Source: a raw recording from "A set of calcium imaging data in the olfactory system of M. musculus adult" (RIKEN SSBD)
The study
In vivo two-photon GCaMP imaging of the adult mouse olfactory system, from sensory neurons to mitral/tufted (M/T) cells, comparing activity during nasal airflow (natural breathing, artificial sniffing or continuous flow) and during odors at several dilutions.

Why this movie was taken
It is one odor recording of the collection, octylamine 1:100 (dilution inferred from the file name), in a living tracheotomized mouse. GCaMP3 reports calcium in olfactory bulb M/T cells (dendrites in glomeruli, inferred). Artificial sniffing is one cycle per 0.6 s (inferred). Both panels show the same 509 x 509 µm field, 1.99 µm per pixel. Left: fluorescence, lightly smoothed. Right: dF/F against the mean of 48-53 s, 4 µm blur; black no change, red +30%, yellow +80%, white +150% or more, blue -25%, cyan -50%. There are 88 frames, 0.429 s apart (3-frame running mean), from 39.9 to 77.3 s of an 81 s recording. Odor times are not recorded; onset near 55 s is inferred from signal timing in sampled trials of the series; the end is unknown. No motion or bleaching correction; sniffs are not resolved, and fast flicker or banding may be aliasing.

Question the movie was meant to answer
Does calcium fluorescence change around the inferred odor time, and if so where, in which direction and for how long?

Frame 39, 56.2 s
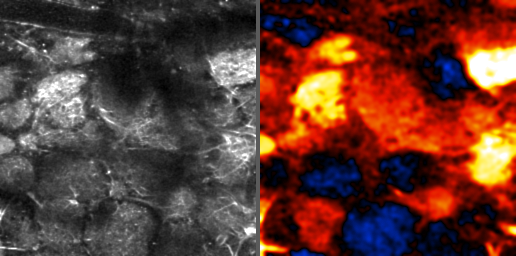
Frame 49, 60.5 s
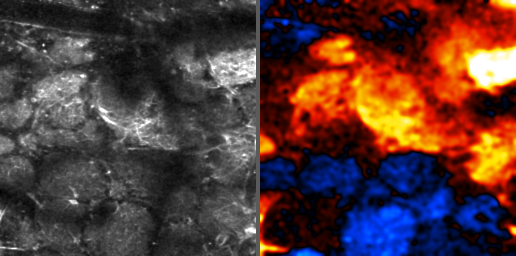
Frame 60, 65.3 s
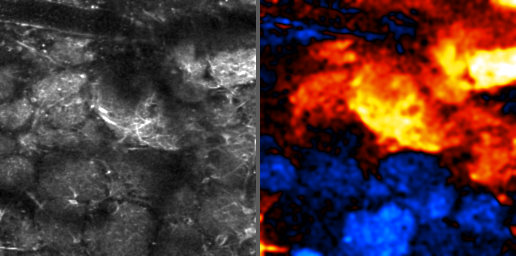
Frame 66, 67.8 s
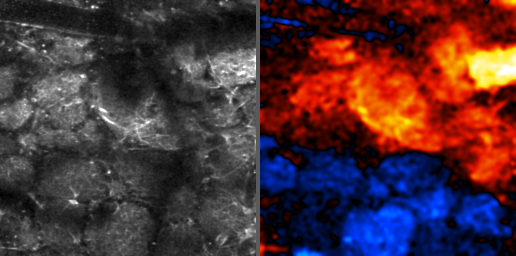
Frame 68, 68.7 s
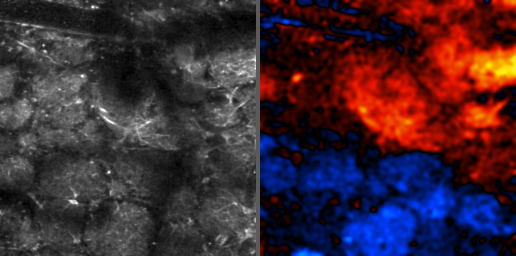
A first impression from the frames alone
One patch is excited at odor onset, goes silent while odor probably persists, then rises strongest as its neighbours collapse, in a different shape. Seen: the patch reaches about +45% at 56.2 s as a rounded, diffuse area, is close to zero at 58-61 s, creeps up from about 62 s, then brightens sharply at 68.7-69.6 s while the upper-right glomerulus, upper-left pair and mid-right patch all fall. The late rise is compact and branched, with one arm running up toward the field edge and, from about 70.9 s, a thin bridge toward the upper-right glomerulus. Notes record that timing repeats in a second trial. Known: some M/T cells and juxtaglomerular neurons respond to odor decrease. Inference: the onset and late phases may come from different cells in the same place (for example a glomerular tuft versus a few tufted or juxtaglomerular cells). Inhibition lifted when the neighbouring glomerulus weakens would also explain the on-silent-on sequence.

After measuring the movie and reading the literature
One bulb patch answers odor onset and offset
In both of two recordings of one field, a small patch of olfactory bulb dendrites lit up briefly when the odor apparently started, fell back almost to its resting level, crept up, and then brightened most as neighbouring areas faded, with mostly, but not provably only, the same pixels active both times.

The tests that would settle the cause are missing: no valve log, varied odor duration, clean-air switch, cell label or input imaging. What follows is seen in 2 of 2 trials of one field and one odor.

A patch of dendrites below the upper-right glomerulus brightened by 67% at the inferred odor onset, fell almost to its pre-odor level by 58 s, crept up from about 61 s, then jumped between 68.3 and 69.6 s and reached +142% at 73.4 s. In the quiet phase it was about 20% below its surround, suggesting suppression (inference). The second trial shows the same sequence, peaking at +147%. Drift and clipping do not explain it, and keeping only every third frame, to undo overlap of the running mean, preserves it. A field-wide search finds one other area with this sequence, at the left edge.

The claim of a different shape is only weakly tenable. Onset and late maps match across trials; with no shared reference the noise-corrected r is 0.79, or 0.91 after removing a planar halo, and none of 185 control positions matched as well. Of the onset pixels, 97% fall inside the late mask. Against full identity, the match inside that mask is lower (0.59-0.80), the branch is relatively weaker at onset, and a part of the onset pattern not explained by the late one repeats between trials at r 0.30-0.49. Spill-over from a bright neighbour could produce this residue, but so could a second set of processes. One structure carrying most of both phases is the better reading, about 70%.

The late rise coincides with a field-wide switch: excited glomeruli reach half-fall at 67.6-68.5 s and suppressed ones begin to recover. This suggests odor offset, though a fixed delay or valve effect cannot be excluded. Release from the upper-right neighbour alone is too simple: upper-left is even more anticorrelated, and after 68.7 s patch and upper-right climb together. Pooled inhibition and sensory-neuron recovery both remain untested.

The record mentions no OFF response; the source paper and Figure S4 were unavailable. The kind is in print. The nearest paper, PMC8474650, reports ON-plus-OFF responses in 28 of 500 glomerular output measurements. M/T dendrites show long-lasting OFF activity attributed to released inhibition, and juxtaglomerular OFF cells track odor duration. External tufted cells showed none in almost 1000 pairs. What remains is a clean example with a pixel comparison suggesting, not proving, that one structure carries both phases.

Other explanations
1. Different cells at onset and late (the reader's inference), or a mixture. FOR: 40-58% of main-movie onset variance not explained by the late map, repeating at r 0.30-0.49; disattenuated r only 0.59-0.80 within the late mask; arm relatively weaker at onset; processes below resolution cannot be separated. AGAINST: 97% overlap and map match above 0 of 185 controls. The residue may be halo or mid-right spill-over. About 25%.
2. Release from the weakening upper-right neighbour alone. FOR: r -0.86 in both trials after 58 s. AGAINST: upper-left fits better (-0.90, -0.94); after 68.7 s patch and upper-right rise together (+0.75, +0.72). About 10-15%. Inhibition pooled over many glomeruli remains open.
3. Sensory-neuron effect (depolarization block, or receptor inhibition with rebound). FOR: brief onset then quiet at 1:100; M/T suppression nearly always mirrored in glutamate input. AGAINST: complex dynamics seen in output, not input. No input channel here. About 30%.
4. Fixed delay from onset. FOR: no valve log, and both trials seem to share one duration. AGAINST: synchrony with the field-wide fall and recovery. About 10%.
5. Valve, flow or pressure change at switching. No clean-air trial; spatial confinement argues against a global one. About 10%.
6. Motion, focus, bleaching, clipping, spill-over. AGAINST: checks. Spill-over adds to the onset halo only. About 2%.
Rivals 2-5 concern cause or timing and are not exclusive with rival 1.

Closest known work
NEAREST: PMC8474650 (passages opened). Two-photon bulb output imaging; 28/500 glomerular measurements show both ON and OFF responses, 2/500 OFF only, 9/500 suppressed; complex dynamics not seen in input. Same: ON plus OFF in one glomerulus. Left as new: only the pixel comparison of the two phases and the partial escape during odor, neither described in the passages read.
PMC13066794 (passages opened): M/T dendrite imaging, long-lasting OFF responses anticorrelated with ON, release of inhibition proposed. Differs: awake, GCaMP6f, 5 s odors, nearly mutually exclusive ON and OFF ensembles.
PMC3578271 (passages opened): juxtaglomerular OFF cells follow offset when duration varies; 4/7 inhibited cells rebound. Differs: cell bodies, synthetic dyes.
PMC4219419 (passages opened): no OFF responses in almost 1000 external tufted cell-odor pairs; mitral cells occasionally, GL interneurons rarely. Weakens the reader's tufted/juxtaglomerular candidate.
PMC8059884 (passages opened): biphasic glutamate input in 3.5% of pairs.
PMC3610170 (passages opened): sniff bursts in awake mice can mimic offset responses.
PMC5719977, PMC11908152 (queried): no passage matched.

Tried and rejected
- Raw onset vs late correlation in a rectangle including mid-right: 0.24 and 0.08, which favoured different shapes; not used because halo and mid-right dominate that box.
- First map match (0.94) shared one subtracted phase; replaced by separate-reference tests, lower before halo removal (0.79) and within the late mask (0.59-0.80).
- Event at 44-45 s as the same pattern: r 0.42 main, -0.57 other; rejected.
- Motion, clipping and upper-right release as single cause: rejected.
- Could the display have produced it? The 3-frame running mean blurs timing by about 0.4 s, so sub-second order is not claimed; taking every third frame keeps the sequence in all 3 phases of both movies. It is a single optical plane, so no projection; the 4 µm blur affects only the color panel, while measurements use the gray panel (lightly smoothed, then a further 1-px Gaussian for maps). The 39.9-77.3 s excerpt cuts off the end of the late phase. Fixed contrast and unknown offset make percentages approximate. Up to 15% of upper-right pixels clip, so its peaks are underestimates.
- Pre-odor noise: about 3% of pixels exceed 12%, so the smaller, dim top-edge areas are not relied on.
- A check failed on import; search allowance used up at a check.

